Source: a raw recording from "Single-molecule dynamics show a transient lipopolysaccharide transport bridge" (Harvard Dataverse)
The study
The authors label one subunit at a time (LptA, B, C, D or E) of the machine that carries LPS from the inner to the outer membrane and film single molecules by TIRF in bacteria (live Escherichia coli, inferred). Other recordings in the collection test altered LptC, an LptC-LptA fusion or LpxC inhibition.

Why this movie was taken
It is one of many fast tracking recordings, collected to measure how each subunit moves; nobody chose it for what it shows. Cells are untreated, with no stimulus. Grey spots are fluorescently labelled LptB, the cytoplasmic ATPase of the inner-membrane complex (tag and dye unknown; '6nm' in the file name is unexplained). Single panel, no cell outlines. 150 frames, 0.10 s apart, 0 to 15.2 s, the start of a 51 s recording. The view is a 30.7 µm square crop, 0.080 µm per pixel, lightly smoothed, background-subtracted, with fixed contrast and no bleach or drift correction. Only the cell side next to the coverslip is lit; spots can vanish by bleaching, blinking or leaving that zone, and some may be dye on the glass. Brightness and spot counts cannot be compared between movies.

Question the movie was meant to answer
How do individual labelled LptB molecules behave over time in untreated cells: do they move or stay in place, how far, and for how long can each be followed?

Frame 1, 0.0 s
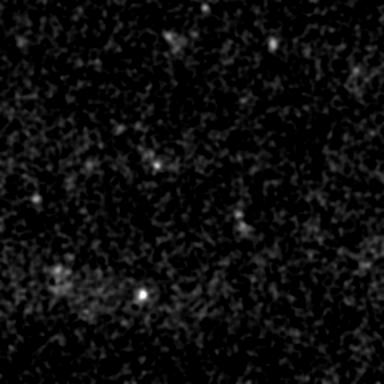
In these bacteria, probably live *E. coli*, the Lpt machine carries lipopolysaccharide from the inner membrane to the outer leaflet of the outer membrane. From other work, an LptB dimer sits on the cytoplasmic face of the LptF-LptG channel and uses ATP to extract LPS. LptC then passes the LPS to a periplasmic bridge of LptA, which docks on LptD-LptE in the outer membrane.

LptB's motion can therefore report on what its complex is attached to. An LptB2FG complex free in the inner membrane should wander, while one bridged to the nearly immobile LptD-LptE should be held in place. LptB loose in the cytoplasm would probably move too fast to form a sharp spot in 0.1 s. The recording tests which of these behaviours occur and how long each lasts.

At the start, sparse labelled LptB molecules already appear as roughly ten separate spots. Several are compact, as expected for molecules that move little during one exposure. The brightest could carry two labels in one dimer, lie closer to the glass, or be stuck dye. A few broader patches, and a close pair of spots, could be moving, out-of-focus or neighbouring molecules. A single frame cannot separate bridged from mobile LptB.

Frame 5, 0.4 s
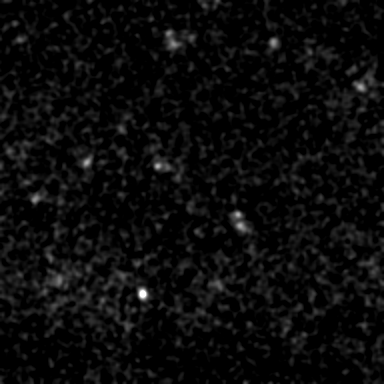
Within these 0.4 s, LptB already shows two kinds of behaviour. Several molecules hold their position: the brightest spot and at least three dimmer ones stay within roughly 0.1-0.2 µm. A protein diffusing in the membrane at 0.1 µm²/s would typically move about 0.4 µm in this time, so these are slower, as expected if their LptB2FG is bridged to LptD-LptE. So short a stretch cannot exclude slow diffusion or, especially for the steady brightest spot, dye on the glass.

Elsewhere LptB is less settled. In the lower left of the field, well away from the brightest spot, a broad patch sharpens into a compact spot at 0.1 s, elongates, then is faint and diffuse again by 0.4 s. A mobile complex that briefly slowed could do this, perhaps through a short-lived bridge, but so could blinking or two molecules in one cell.

The close pair nearly vanishes at 0.2 s and returns in place, which favours blinking over departure and shows that one dim frame does not mean release.

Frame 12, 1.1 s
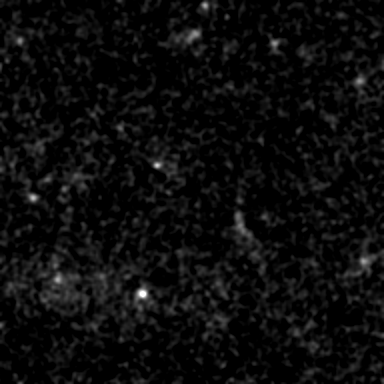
Most held LptB molecules stay held for over a second. The brightest and at least three dimmer ones keep their places from 0.4 to 1.1 s, within about 0.2 µm. Freely diffusing membrane complexes should have spread by more than half a micrometre, so bridging looks more likely, though dye on the glass remains possible. Another molecule creeps roughly 0.4 µm while its neighbours stay put, so it is probably diffusing slowly.

In the lower left, the hazy LptB signal sharpens strongly at 0.7-0.8 s, about half a micrometre from where it was sharp at 0.1 s, then blurs and dims again by 1.1 s. A mobile complex that briefly slowed, or a second molecule lighting up, would both do this.

One LptB left of the centre is lost after 0.5 s and does not return by 1.1 s; bleaching or release would look the same.

The close pair dims to one spot, sharpens at 1.0 s, then becomes a streak about 2 µm long. That weakens my blinking-only reading: LptB may be moving along the cell during one exposure. Covering that length in 0.1 s would be fast for a membrane complex, so loose cytoplasmic LptB or several dim molecules are alternatives.

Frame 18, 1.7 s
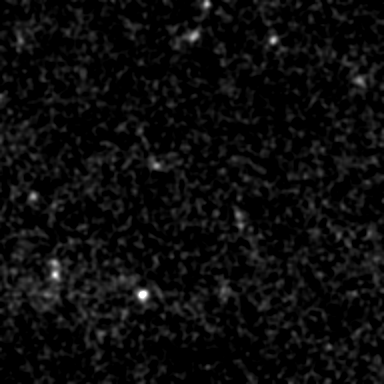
In the lower left of the field, the LptB that was sharp at 0.7-0.8 s and then blurred seems to settle again. It sharpens at 1.2 s within about 0.3 µm of that earlier place, keeps to it for about 0.3 s, then creeps about 0.3 µm toward a fainter neighbour roughly 1 µm away. Capture of a mobile complex followed by slow motion could do this, but the return to nearly the same place makes recovery from a dim dye state at least as likely. The neighbour flickers in place, so the final pair is not one molecule dividing.

The brightest LptB and the held ones to its left and near the centre remain within about 0.1-0.2 µm, extending their holds to 1.7 s. A molecule near the top fades by 1.4 s and reappears within 0.3 µm, probably after blinking. At the right edge, another sharpens only briefly at 1.2 s, then is lost.

The streaking signal alternates between compact spots and a line about 3-4 µm long at 1.4 s. Because even cytoplasmic LptB would rarely cover that in 0.1 s, several dim molecules in one cell now seem likelier than the single runner I suggested.

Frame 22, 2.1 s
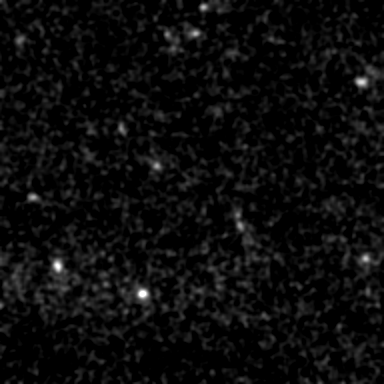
In the lower left, an LptB that had seemed to settle is moving again. It shifts roughly 0.7 µm toward its fainter neighbour by 2.0 s, blurring at 1.9 s, and the two end as one bright, slightly elongated spot at 2.1 s. This pace suits a mobile inner-membrane LptB2FG, so any capture near 1.2 s was probably brief or never happened. The merged spot probably holds two unresolved molecules and does not show that they bind each other. Alternatively, the first may have gone dark while the neighbour brightened.

The brightest LptB and those to the left, near the centre and at the upper right stay within about 0.2 µm, as bridging would predict.

Near the top, one LptB fades after 1.7 s and does not clearly recover; another nearly vanishes but returns in place by 2.1 s. These losses cannot be timed as release.

The formerly streaking signal repeatedly shows two sites about 1 µm apart, strengthening the case for several molecules in one cell.

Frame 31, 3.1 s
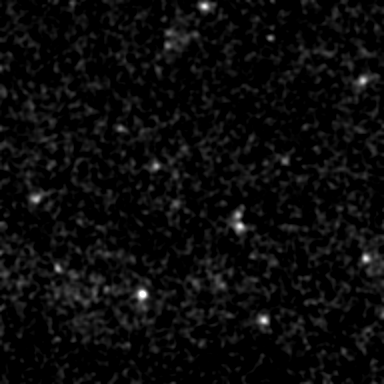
In the lower left, what had merged was two LptB molecules that came close without staying together. The elongated spot resolves by 2.4 s into two about 0.8 µm apart. The upper one is lost after 2.8 s, while the lower holds its place within about 0.1 µm, dimming by 3.1 s. That supports my two-molecule reading, though bleaching, blinking or departure could explain the loss.

Toward the lower right, another LptB becomes sharp. A faint signal at 2.8 s, elongated at 2.9 s, shifts by about 0.6 µm and becomes a compact, bright spot at 3.0 s that is still there at 3.1 s. A mobile complex may have just been captured by a bridge, but dye recovery or arrival in the lit zone fits equally well, and two sharp frames cannot show a hold.

At the right edge, an LptB present since 2.1 s has stayed within about 0.1 µm for a second, as bridging would predict. The two sites near the centre-right, about 1 µm apart, barely move, so they are probably two slow molecules rather than a runner. The brightest and other held LptB stay within about 0.3 µm, extending several holds to about 3 s. The left one dims at 2.7 and 2.9 s yet returns, as blinking would predict.

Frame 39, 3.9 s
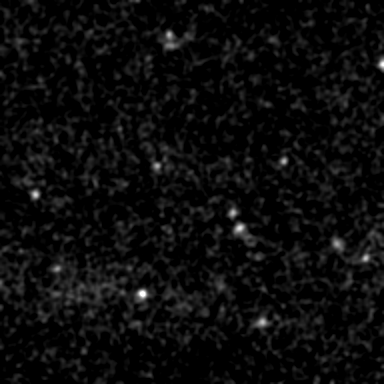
Toward the lower right, the LptB that had just become sharp looks more like a held molecule than a passing one. It fades by 3.5 s, then brightens by 3.8 s within about 0.3 µm of where it was. A free inner-membrane LptB2FG would probably have drifted farther in 0.8 s, so bridging plus blinking is the simpler reading, although slow diffusion or dye on the glass remains possible. The left LptB flickers and returns in place in the same way.

The upper-right LptB dims at 3.6 s and is gone by 3.8 s, ending a hold followed almost from the start. A bright spot then appears about 2 µm away at the field edge, but that is too far for a membrane complex in 0.1 s, so it is probably another molecule. Bleaching or release could explain the loss.

In the centre-right pair, the upper LptB shifts about 0.4 µm between 3.6 and 3.8 s, widening the gap to about 1.4 µm. That suits slow diffusion or a brief release, with no coordinated movement.

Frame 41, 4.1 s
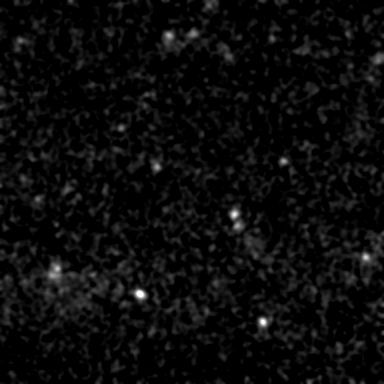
Most held LptB stays held over this short interval, and the lower-right molecule now makes a stronger case. It tightens from a slightly elongated spot at 3.9 s to a bright, compact one within about 0.15 µm, so its site has now been occupied on and off for about 1 s. That fits LptB2FG bridged to LptD-LptE, with dye on the glass still possible. The brightest LptB and those near the centre also stay within about 0.2 µm.

In the centre-right pair, the gap that had widened to about 1.4 µm closes again to about 1.0 µm, but the upper LptB does not go back. It keeps the new place it reached at 3.8 s, about 0.35 µm from its earlier one, and the lower LptB moves toward it. A slip to another tethered position, or a second molecule lighting up close by as the first went dark, would explain the upper shift better than position error.

At the right, the broader of two neighbouring LptB spots is gone at 4.0 s and has not returned, while the other holds. Bleaching, blinking or release could explain this. In the lower left, LptB broadens into two lobes about 0.7 µm apart, through motion during the exposure or a second molecule reappearing.

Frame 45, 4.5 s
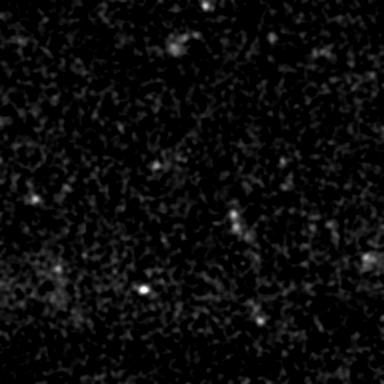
The brightest LptB, until now my best example of a held molecule, moves about 0.45 µm, mostly between 4.2 and 4.4 s, while the LptB left of centre and the centre-right pair stay in place. That rules out stage drift and weakens my suspicion of stuck dye. A complex that slipped or briefly left its bridge, slow diffusion, or movement of that one cell could each explain it.

Near the top, another LptB signal shifts about 1 µm over 0.4 s and ends broad, as expected for mobile inner-membrane LptB2FG. At 4.2 s it is elongated, so two molecules taking turns are also possible.

In the lower left, one of the two lobes is lost by 4.2 s, while the other stays within about 0.15 µm. This favours two molecules over one moving during the exposure.

A third signal lines up with the centre-right pair by 4.5 s, further supporting several LptB molecules in one cell. The lower-right LptB dims but keeps its site.

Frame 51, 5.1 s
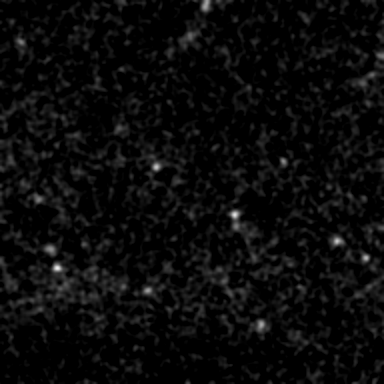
The brightest LptB abruptly loses its steady state. It keeps its place to within about 0.1 µm through 4.9 s, then dims sharply at 5.0 s and lies about 0.3-0.4 µm away by 5.1 s. If one label of an LptB dimer had bleached, the spot would dim without shifting. The shift instead suggests that a complex slipped or began leaving its bridge, or that one of two close, unresolved molecules went dark.

Near the top, LptB stays put from 4.6 to 4.9 s, then smears and reappears roughly 1.5 µm away. A brief hold followed by release could do this, although the earlier signal at the second site keeps two alternating molecules likely.

In the lower left, a second LptB appears at 4.9 s, about 1.6 µm from the held one, and stays within about 0.3 µm. Capture, dye recovery or entry into the lit zone all fit.

The lower-right LptB has kept its site to within about 0.4 µm, for roughly 2 s so far.

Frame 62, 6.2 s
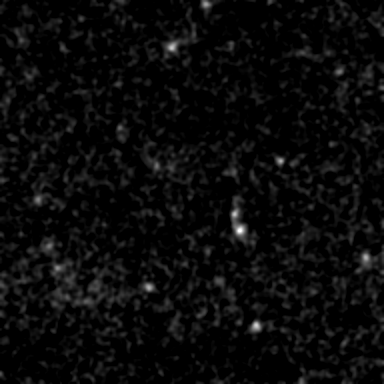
The LptB that was brightest has changed from held to restless. After dimming at 5.0-5.2 s it regains much of its brightness by 5.7 s, so blinking or a move within the lit zone fits better than a bleached label. It now shifts by about 0.15 µm from frame to frame, against about 0.05 µm before 4.0 s, yet stays within about 0.5 µm, going dark for a moment at 6.0 s. An LptB2FG that lost its bridge but stayed in a small membrane area, or on a loose tether, would move like this. Dye stuck to the glass should not.

Near the top, LptB is diffuse at 5.1 s and streaked at 5.3 s, then compact by 5.7 s about 1.5 µm away and within about 0.3 µm through 6.2 s. This is the site already occupied at 4.6-4.9 s, so two molecules alternating fits at least as well as capture of a wandering one.

The lower-right LptB shifts about 0.4 µm by 5.5 s, then stays within about 0.1 µm. At the right, one of two neighbours fades without moving far and is gone by 5.8 s, apart from a faint signal at 6.0 s. In the centre-right pair, the upper LptB holds while the lower creeps away, widening the gap from about 0.9 to 1.4 µm, so the two move independently.

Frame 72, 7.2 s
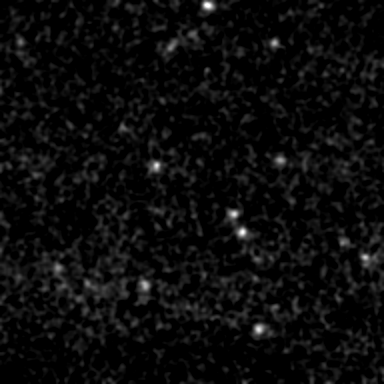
The LptB near the top now looks less like a single captured molecule. Its site stays occupied within about 0.2 µm through 6.9 s, but at 7.0 and 7.2 s signal sits both there and roughly 2 µm away. Two molecules, probably in one cell, now seem likelier than the capture I considered at 6.2 s.

The former brightest LptB, below and left of the centre, stays restless. It returns to nearly full brightness at 6.5-6.7 s, dims by 6.9 s and wanders over up to about 0.7 µm by 7.1 s. Repeated recovery points to blinking or to movement in and out of the lit zone rather than a label bleaching for good, and the wandering fits an unbridged or loosely tethered complex.

The lower-right LptB stays within about 0.1 µm until 6.7 s, then shifts about 0.3 µm, extending its occupancy to roughly 4 s. A tight hold broken by a small move would fit a change of anchor as well as a flexible tether.

In the lower left, the second LptB is lost after 6.4 s while its held neighbour keeps its place. At the upper right, LptB lights up at 7.2 s within about 0.2 µm of a site that was occupied until about 4.7 s, so this is probably dye recovery or a reused place.

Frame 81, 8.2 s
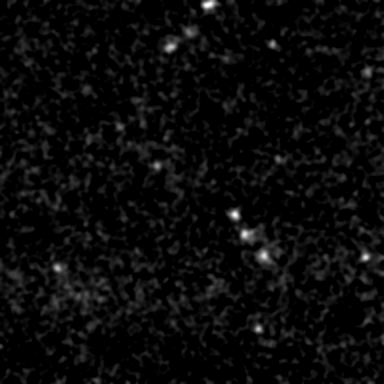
A third LptB near the centre-right pair becomes clearly visible and then drifts, probably as a slowly moving inner-membrane complex. It is faint at 7.2-7.3 s, compact by 7.5 s, and about 0.9 µm farther along by 8.2 s. Over the same time the upper LptB stays within about 0.1 µm and the middle one creeps about 0.4 µm. Three spots in a row over about 4 µm fit several molecules in one long cell, or in two cells end to end, with bridged and unbridged complexes probably side by side.

The LptB that lit up at the upper right at 7.2 s keeps its site within about 0.3 µm for 1 s, apart from a dark moment at 7.5 s, as a loosely held but blinking molecule would. The lower-right LptB stays within about 0.1 µm of its latest place, about 5 s after it first became sharp.

Near the top, two LptB spots about 2 µm apart are both clear at 8.2 s, strengthening the two-molecule reading. Below and left of the centre, the former brightest LptB dims after 7.5 s and is lost by about 8.0 s, roughly 1 µm from where it was held at the start. Bleaching, blinking or escape from the lit zone would fit.

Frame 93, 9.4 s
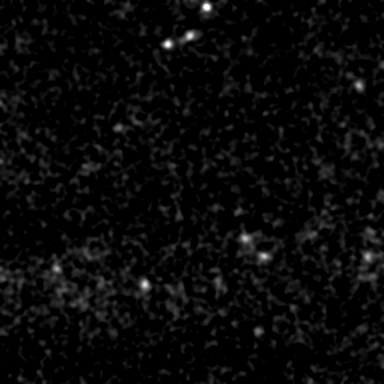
Two LptB molecules in the centre-right row now go from moving to held. The lowest, which travelled about 0.9 µm before 8.2 s, stays within about 0.1 µm to 9.4 s. The middle one creeps about 0.4 µm more by 8.4-8.6 s, then also stops. Wandering followed by a hold is the order expected if a bridge catches LptB2FG, though a pause at a barrier in the membrane could look the same. The upper one dims between 8.2 and 8.4 s and shifts about 0.35 µm, to within about 0.2 µm of its place before 3.6 s; a slip between tethered states, or loss of one of two close molecules, fits.

Near the centre, an LptB held within about 0.1 µm since the start goes dark in place after 9.3 s. Bleaching or release followed by fast blurring would look alike, so 9.3 s is a lower limit on that hold.

Near the top, the pair about 2 µm apart trades brightness at fixed sites, supporting two blinking molecules. The upper-right LptB relit at 7.2 s fades by about 8.8 s; nearer the edge, two sites almost 2 µm apart are both visible at 9.0 s, so two further molecules are likely. The lower-right LptB is dimmer and flickers. At 9.4 s, LptB lights up where the former brightest was lost.

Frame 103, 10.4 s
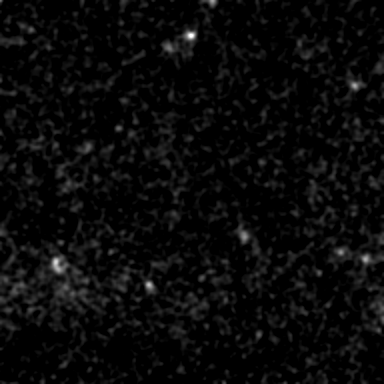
One LptB now shows why brightness and mobility must be read separately. At the site of the former brightest, below and left of the centre, it shifts about 0.6 µm from 9.4 to 9.8 s while bright, dims sharply at 9.8 s, brightens again at 10.0 s and then stays within about 0.4 µm at about half brightness. This suits an unbridged or loosely tethered complex whose label blinks or moves in and out of the lit zone; a single bleaching step would not reverse.

At the right, LptB that had kept its place within about 0.1 µm since 2.1 s fades by 9.7 s, is dark for about half a second, and returns within about 0.1-0.2 µm at 10.2-10.4 s, probably after blinking at a held site. A neighbour appears about 2 µm away.

In the centre-right row, the lowest LptB keeps its place through 9.9 s, a hold of about 1.7 s, flickers faintly at 10.2 s, then is lost. The middle one remains, so the loss is not focus drift; bleaching, blinking or release fit.

The top pair keeps both sites, while a third LptB there creeps about 0.5 µm to the edge of view. The lower-left LptB regains an intermittent second lobe 0.5-0.7 µm away, again suggesting two molecules.

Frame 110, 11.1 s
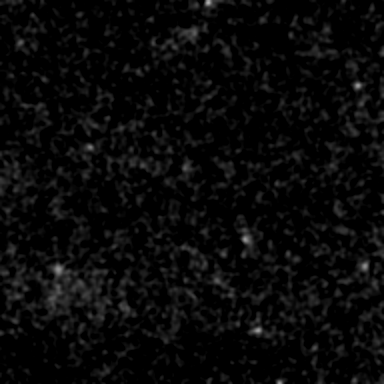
At the right, an LptB that had been held for about 7 s now moves. Since returning at 10.2-10.4 s it has crept about 0.6 µm, where before 9.6 s it stayed within about 0.1 µm. Release from a bridge into slow membrane diffusion fits, although the half-second gap means another molecule could have lit at the same place. Its neighbour is lost.

Elsewhere, tracks end or dim without any change in place. Below and left of the centre, LptB dims at 10.5-10.6 s while staying within about 0.2 µm and is gone by 10.8 s. Fading in place favours bleaching or a dark dye, though release followed by fast blurring would look similar. In the lower left, LptB goes from a hooked, bright signal to one compact spot by 10.5 s, then stays dimmer within about 0.2 µm, as expected if one of two molecules there went dark.

The upper-right LptB is nearly lost at 10.6 s but returns at its site, and the second site about 2 µm away is lit with it at 10.8 s, supporting two molecules. The lower-right LptB also reappears in place at 11.0 s after about 0.3 s dark. The top pair fades abruptly at 11.1 s, too late to interpret.

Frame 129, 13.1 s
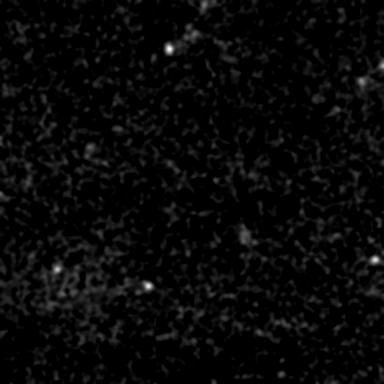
Toward the lower right, LptB fades away without one clean ending: compact at 11.1 s, largely gone by 11.4 s, with dim flickers in place until about 12.2 s. Bleaching, a long dark state or release would fit. Its roughly 9 s of intermittent visibility was not one fixed hold, because it moved about 1 µm in all since 3.0 s, with tight holds of about a second at 5.5-6.8 and 7.1-8.3 s. A complex changing anchors, or several molecules in turn, could do this.

Longer holds continue. In the lower left, LptB has kept one place within about 0.1 µm since 2.4 s, now for almost 11 s, while another flashes 1 µm away at 11.7 s. The middle LptB of the centre-right row has stayed within about 0.15 µm since 8.6 s.

At the right edge, LptB stays within about 0.5 µm until 12.8 s, apart from a dim spell near 11.7 s, then lies about 0.8 µm away at 13.1 s. Others stay put, so continued membrane diffusion fits, though another molecule could have lit there.

The top pair's fade at 11.1 s was probably blinking: both return in place by 11.4 s. Below and left of the centre, LptB appears faintly at 12.4 s and brightens, this time staying within about 0.1 µm, close to where LptB was lost at 10.6 s.

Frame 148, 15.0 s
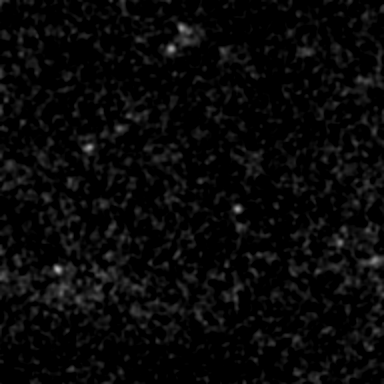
In the centre-right row, the middle LptB leaves the place it had held since 8.6 s. Between 13.2 and 13.5 s its signal shifts about 0.7 µm and turns faint and diffuse, as release into the membrane would look, though partial bleaching or a second dim molecule could contribute. At 13.5 s a compact LptB appears about 1.6 µm away while the diffuse signal is still there, so it is probably another molecule. It wanders over about 0.4 µm until 13.8 s, then stays within about 0.1 µm to 15.0 s. Capture by a bridge would give this order, but the place lies within about 0.2 µm of one the upper LptB occupied until about 10.2 s, so recovery of a dark dye at an old site is as likely.

At the right edge, LptB moves back and forth within about 0.8 µm rather than continuing away. This favours a loosely confined or slowly diffusing complex, clearly more mobile than the one held there before 9.6 s.

In the lower left, LptB flickers but stays within about 0.1-0.2 µm, at the place it has held since 2.4 s, now for more than 12 s. The LptB below and left of the centre, held for about 1 s, is gone by 13.7 s without prior drift; bleaching, blinking or release would fit.

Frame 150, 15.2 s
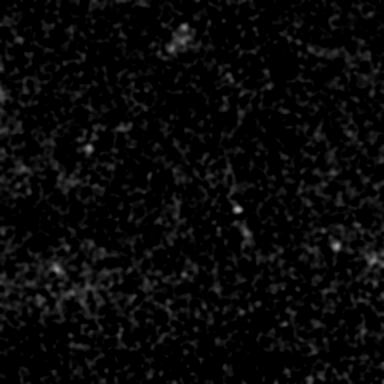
Over these last 0.2 s most LptB molecules stay put, with no clear capture or release. The centre-right LptB that settled at about 13.8 s remains within about 0.1 µm, stretching its hold to about 1.4 s, while its faint, elongated neighbour shifts by up to 0.5 µm, as a slower-wandering or second dim complex might. The lower-left LptB also keeps its site, now for nearly 13 s, though it dims and blurs. At the right, another LptB sharpens while moving about 0.3 µm, too briefly to call capture.

Near the top, both sites about 2 µm apart remain occupied, with diffuse signal between them at 15.0 and 15.2 s, perhaps a third, mobile LptB.

Overall, untreated LptB shows a mixture of held and wandering molecules, as expected if bridged and free LptB2FG coexist. Blinking and bleaching make the observed holds lower limits, and motion alone cannot prove bridging to LptD-LptE.

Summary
LptB2 powers LPS extraction by LptFG. From other work, LptC and LptA then form a bridge to LptD-LptE in the outer membrane, where proteins are essentially immobile (PMC11912417). A bridged complex should be held in place, while an unbridged one should wander in the inner membrane.

Sparse LptB molecules did both, and some apparently switched. The brightest was held for 4.0 s, shifted about 0.4 µm, then wandered about 1 µm from its start and was lost at about 8.0 s. At the right edge, LptB was held from 2.1 to 9.6 s, went dark, and moved after returning at 10.2 s. At the centre-right, one LptB travelled about 0.9 µm and stopped at 8.2 s; another crept, stopped at 8.6 s and moved off after 13.2 s. The lower-right LptB, seen on and off for about 9 s, moved about 1 µm in small steps between holds. Near the top, two molecules alternated. Neighbours changed independently, with no coordinated response, as expected in untreated cells.

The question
The movie largely answers it. Held LptB shows no motion beyond the position error of about 0.05 µm: near the centre for 9.3 s, at the lower left for nearly 13 s (2.4-15.2 s), at the right edge for about 7.5 s. Moving LptB shifts 0.15-0.2 µm per frame, roughly 0.02-0.2 µm²/s, often within less than 1 µm. Apparent jumps of 1.5-2 µm were usually better explained by two molecules.

About two thirds of one-second stretches of trackable LptB stay within 0.1 µm, as in another LptB recording; in one LptE recording about nine tenths do. This favours a held fraction plus a mobile one, but signal differs between movies and fast LptB escapes tracking.

Visible spells range from one frame to almost the whole movie. Blinking and bleaching make holds lower limits, and long occupancies may combine molecules. Bridging remains an inference. Dye on the glass is not excluded for spots that never move, though the long-lived spots in the other LptB recording lay on or beside cells.

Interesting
1. LptB seems to switch between held and mobile within seconds, in both directions: held to mobile at about 4.0 s (brightest), 10.2 s (right edge) and 13.2 s (centre-right), mobile to held at 8.2 and 8.6 s (centre-right). Bridges may form and break on this timescale. Confidence: moderate for changes in motion, low for bridge making and breaking. Tracking a bridge-deficient LptC, and LptB with LptD in two colours, would test this.

2. Some LptB moves in small steps between tight holds. The lower-right molecule was tight at 5.5-6.8 and 7.1-8.3 s, at places about 0.3 µm apart. The upper centre-right signal shifted about 0.35 µm at 3.7 s, held, then at 8.3 s came within about 0.2 µm of its first place. Neighbouring LptD-LptE anchors, small membrane domains or alternating molecules could do this. Other membrane proteins also show confinement: TonB, in the inner membrane, to about 0.27 µm radius (PMC5147803). Confidence: low to moderate. Cell outlines and fixed-cell blinking controls would help.

3. LptB spots often sit in diffuse haze, especially at the lower left. It could be fast cytoplasmic or unbridged LptB, out-of-focus molecules or autofluorescence. Confidence: low for a free pool. Millisecond stroboscopic imaging, unlabelled cells and LptFG depletion could distinguish these.

